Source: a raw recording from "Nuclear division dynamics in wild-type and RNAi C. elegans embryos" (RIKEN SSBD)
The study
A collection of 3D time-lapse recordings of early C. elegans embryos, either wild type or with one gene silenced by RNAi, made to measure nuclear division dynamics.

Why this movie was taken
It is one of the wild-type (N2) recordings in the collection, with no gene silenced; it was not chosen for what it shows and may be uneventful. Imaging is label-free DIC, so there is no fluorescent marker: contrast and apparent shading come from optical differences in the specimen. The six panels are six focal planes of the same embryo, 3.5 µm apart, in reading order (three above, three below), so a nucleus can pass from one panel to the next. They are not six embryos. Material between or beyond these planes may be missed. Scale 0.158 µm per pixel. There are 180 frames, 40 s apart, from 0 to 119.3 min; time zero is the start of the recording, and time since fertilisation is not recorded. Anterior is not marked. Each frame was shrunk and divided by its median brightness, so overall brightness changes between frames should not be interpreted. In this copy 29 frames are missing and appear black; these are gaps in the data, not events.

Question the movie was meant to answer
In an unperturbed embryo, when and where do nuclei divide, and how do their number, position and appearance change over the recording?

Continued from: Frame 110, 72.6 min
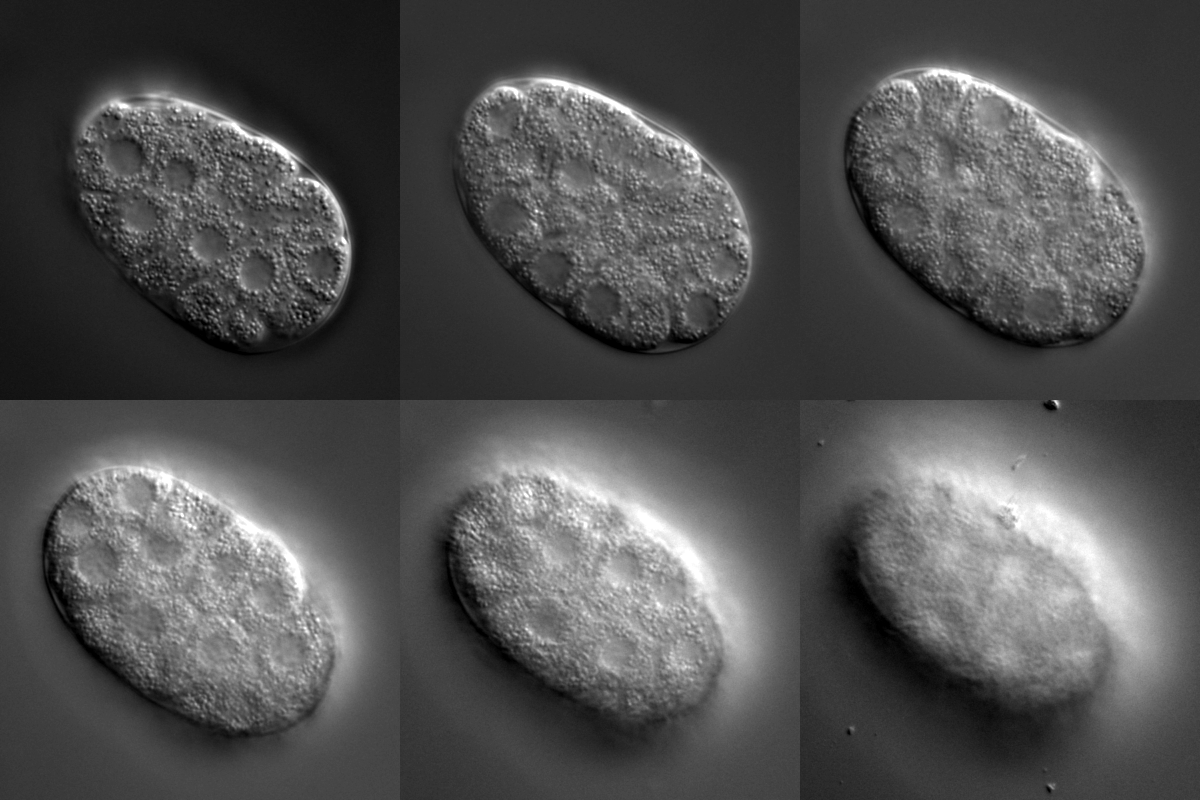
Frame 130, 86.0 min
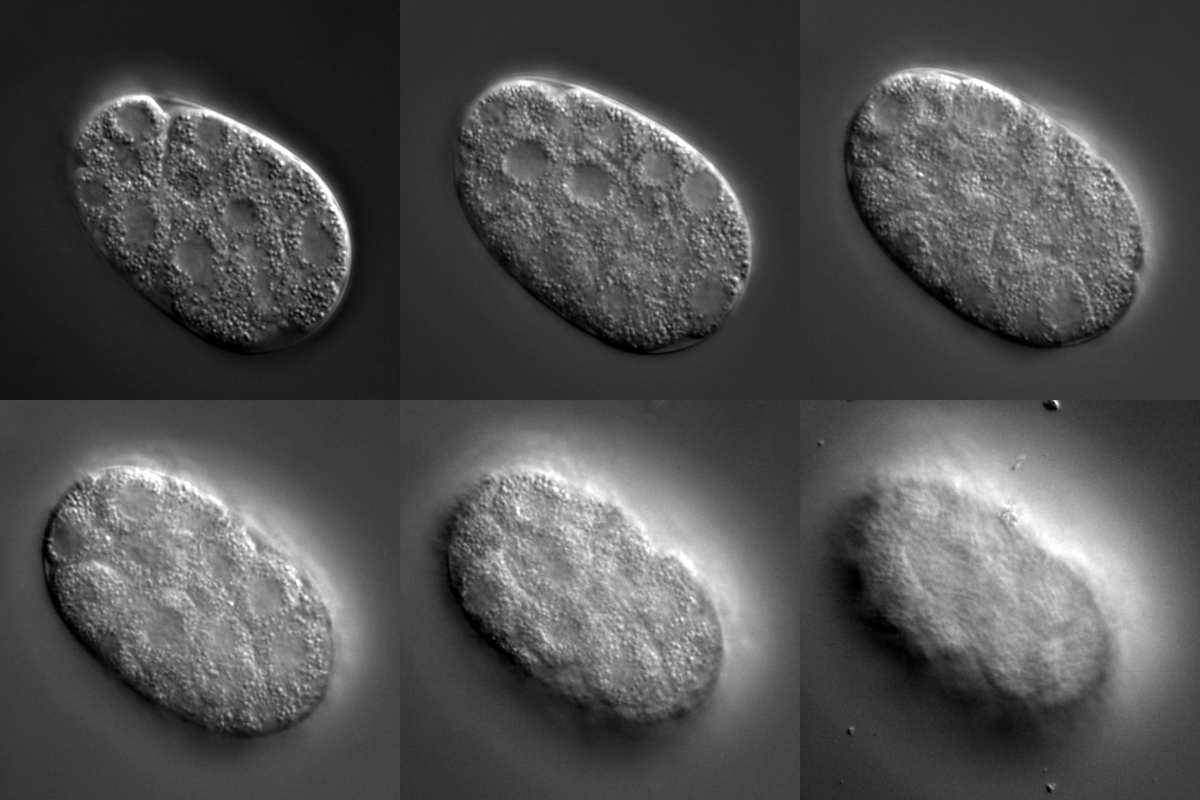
The sixteen AB-derived cells are now entering mitosis, while E's two daughters stay in interphase and move inward. The AB nuclei enlarge and stay round until 81.3 min. By 84.0 several first-plane nuclei are broad or irregular, and by 86.0 one has given way to a narrow granule-poor region. Outlines also fade in the deeper planes, suggesting a near-synchronous wave of envelope breakdown. It comes about 24 min after the last AB mitosis, versus roughly 16 before, so the cycle is lengthening.

MS's daughters have probably divided: their surface notch smooths, and two outlined nuclei on that flank at 86.0 are probably their progeny. C's daughters probably divide too, their large nuclei elongating and fading by 78.6–80.0 min.

The posterior E nucleus can be followed from the first plane at 77.3 to the second by 82.6, joining its sister; both are now large and round there. As it sinks, the neighbouring P4 nucleus appears to rise toward the first plane by 85.3 and a cleft opens between the cells. This fits ingression with neighbours closing over E, as other work describes [PMC3583717], although cell apices cannot be traced. In other work, an added gap phase delays E division during gastrulation. A deeper posterior cleft from about 79.3 min probably reflects rounding of C's progeny.

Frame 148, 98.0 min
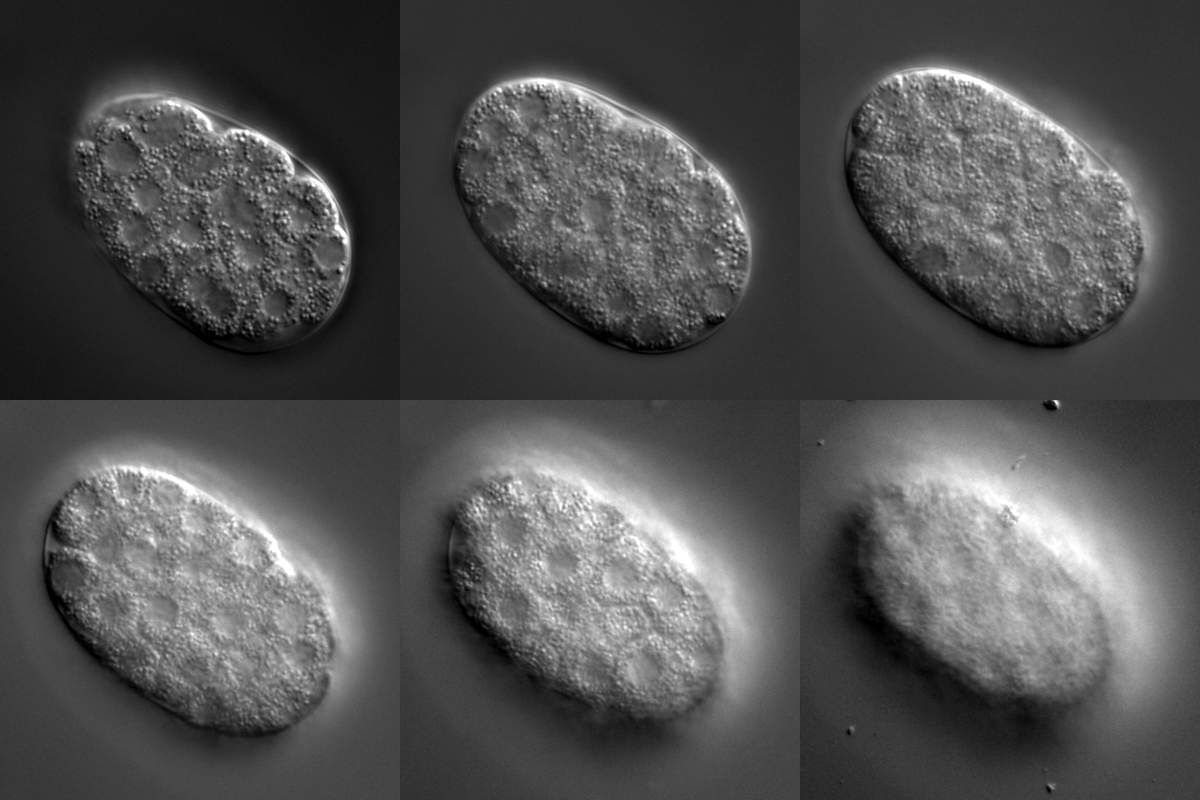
The AB lineage has completed its next synchronous division, probably taking sixteen cells to thirty-two. Most AB nuclear outlines in the first plane are lost by 88.0 min. Small round nuclei are re-forming by 90.0–92.0 min and become sharper by 98.0 min, when they crowd the first plane and recur through the fifth. They are smaller than their parents' nuclei, as expected when cells divide without growing. Roughly forty or more cells is an inference, since depths overlap.

E's daughters lag again, then enter mitosis themselves. Their large nuclei outlast the AB mitosis and by 90–92 min reach the third plane, supporting inward movement. The posterior one loses its outline by 93.3 and the anterior one by 94.0, with no intact large nucleus appearing deeper. The anterior cell's smooth region then persists as two areas at different depths. This suggests that both are dividing inside the embryo, about 40 min after their birth, while AB has passed through two mitoses.

On the flank carrying MS's progeny, nuclei still visible at 94.0 min fade by 96.0–98.0 as surface notches deepen, probably through mitotic rounding, although gastrulation movements may contribute. The earlier posterior cleft closes by about 90–92 min, so it was a temporary opening.

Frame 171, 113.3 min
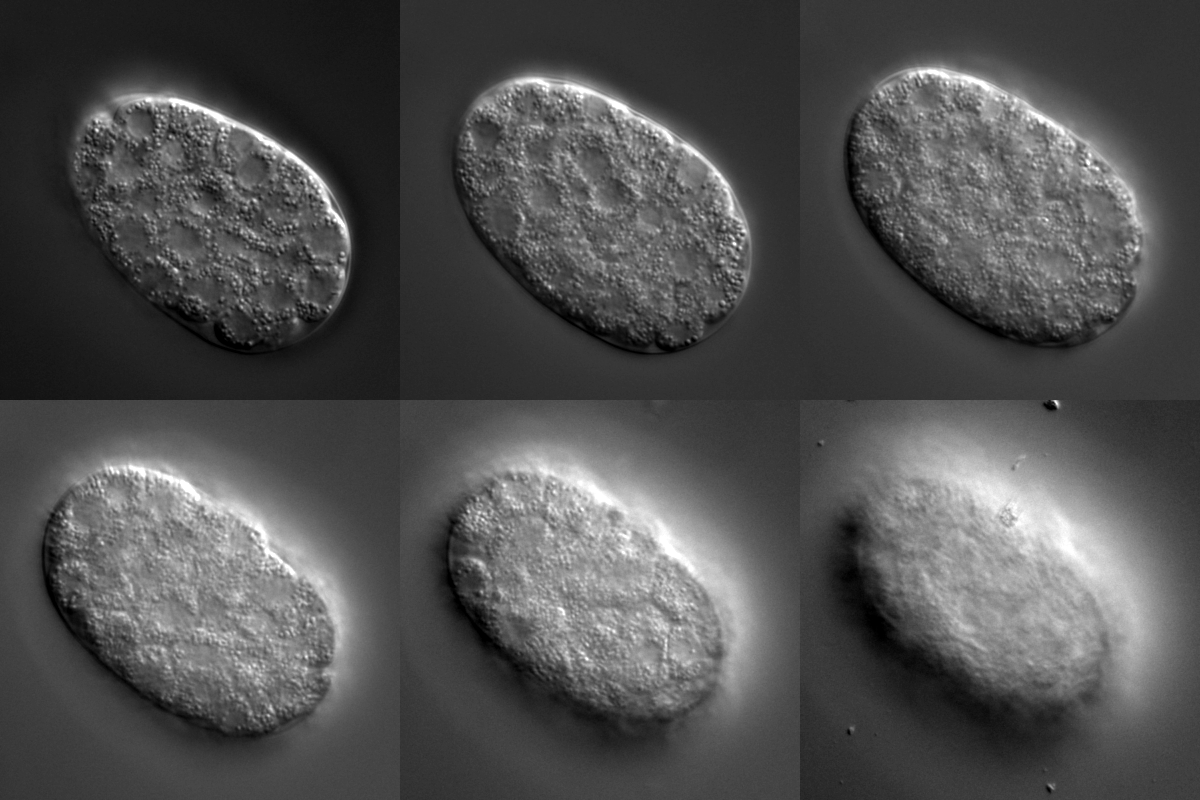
The AB lineage has passed through another interphase and is probably entering its next mitosis, from about thirty-two cells toward sixty-four. Its small nuclei enlarge and become crisply outlined by 103.3 min, and most stay round at 110.6. By 113.3 many outlines in the first, fourth and fifth planes have faded or become irregular, narrow granule-poor areas, consistent with near-synchronous envelope breakdown and spindle assembly. This comes roughly 26 min after the previous AB breakdown, so the cycle remains long. A surface cell opposite the MS flank also rounds up, opening gaps beneath the eggshell.

On the MS flank, surface notches mostly smooth by 110.6 min in the upper planes and round nuclei are present there, supporting mitotic rounding as their main cause. At least one remains outlined at 113.3, out of step with AB.

E's daughters have probably completed their division inside the embryo. Where their two nuclei broke down, a pair of round nuclei reappears in the third plane by 100.6–102.0 min and another pair is present in the second by 104–106, making a cluster of four. They keep smooth outlines as AB breaks down, rising slightly toward the second plane. Membranes between them are incomplete, so an MS contribution cannot be excluded.

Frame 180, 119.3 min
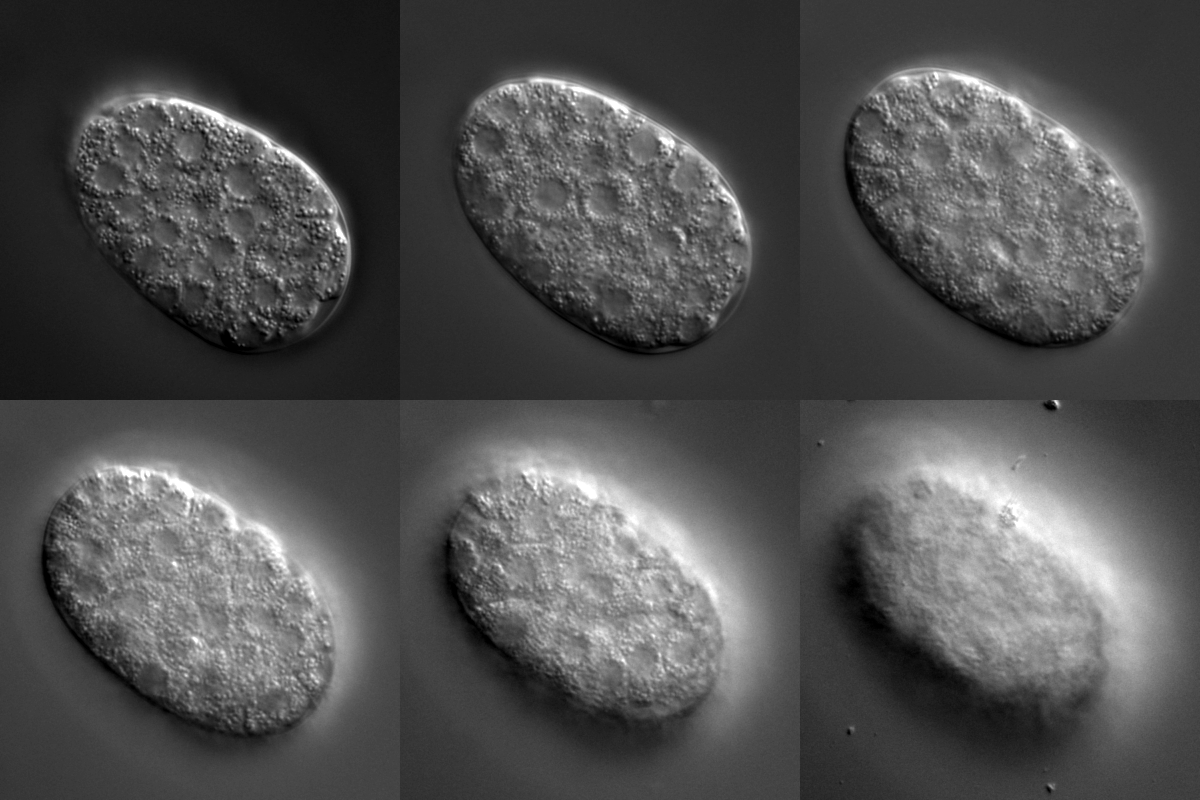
The AB lineage has probably completed most of its next division round, moving from about thirty-two AB cells toward sixty-four by the end of the recording. Round nuclei reappear in the first plane from about 114.6–116.0 min. By 119.3 they are small, crisp and closely spaced, and several more are outlined in the fifth plane, where only indistinct smooth areas were visible at 113.3. This fits envelope re-formation and nuclear import. The deeper nuclei sharpen later, suggesting that AB synchrony is loosening, but without a full count I cannot prove that every cell divided.

Two larger round nuclei lie side by side near the embryo's centre in the second plane. They hold these positions through the surface mitoses, so they belong to a slower internal lineage and are probably two of E's four granddaughter-generation cells, still in interphase. Smooth areas for the other pair lie beside them. This supports an internalised gut primordium on its own clock, though an MS identity for some cannot be excluded.

The mitotically rounded surface cell flattens again. On the MS flank, clefts shift and multiply around 116.0 min, then become shallower, through cell rounding, gastrulation movements or both.

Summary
The embryo converts one polarised zygote into lineages that divide on separate clocks. In other work, PAR polarity sets the unequal cleavages and unequal inheritance of cell-cycle regulators sets the timing. Here the zygote cleaved between 4.7 and 8.0 min, giving a smaller posterior P1 at the end where the pronuclear complex began. AB then divided about two minutes ahead of P1, making four cells by 21.3 min. ABa and ABp divided by 34.7 min, EMS by 37.3 and P2 by 39.3, while the embryo rolled about its long axis. AB cells divided again near 47, 64, 90 and 116 min, and nuclei became smaller and more crowded. MS and E divided around 53–54 min, then C by 58, and P3 at about the time of the 64 min AB round. E's two daughters moved inward while AB passed through two mitoses, and probably divided inside the embryo around 93–98 min.

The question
Largely answered until about 66 min. The movie dates the divisions: one cell at 0 min, two by 8.0, four by 21.3, six by 34.7, seven by 37.3, eight by 39.3, twelve by about 48, fourteen by 54–56, fifteen by 58 and probably twenty-four by about 66. Nuclei break down, give way to granule-poor spindle regions, re-form small on either side of new boundaries, then swell. AB mitosis stays nearly synchronous (31.3, 45.3, 62.6, 86.0, 113.3 min), while the nuclei of E's, MS's and C's daughters remain round in the 62.6 min frame. After about 66 min, overlapping depths and untraced deep cells make counts (roughly forty or more by 98.0 min) inferences, and the later histories of C, D and P4 are incomplete.

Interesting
1. The AB cycle lengthens abruptly. Breakdown-to-breakdown intervals are about 14–16 min until 61 min, then about 24 and 26 min. Falling cell size, titrated maternal factors or slower replication could explain this. I am fairly confident of the trend, but not its cause. Tracking histone and PCNA reporters in normal and size-altered embryos would separate S phase from mitosis.

2. The embryo rolled as ABa and ABp divided (30.7–37 min), EMS shifting first and P2, at the posterior pole, later. Spindles confined in depth by the eggshell, or the chiral cortical flows reported in dividing AB cells [PMC7394549], could drive it. The early roll is clear, but its cause is not. Myosin imaging under varied compression, with handedness scored across embryos, would test this.

3. E's daughters ingress on a slow clock. Their nuclei sink one after the other from the first plane to the second between about 69 and 83 min, reach the third by about 92, and break down only at 93–94, about 40 min after birth. Four round nuclei then form a central cluster that outlasts the next AB mitosis. Confidence is good for the nuclear paths to 92 min and moderate for the division and the cluster's identity. An *end-1* reporter with membrane and myosin markers would confirm identity, and forcing early E division would test whether the long cycle is needed for ingression.

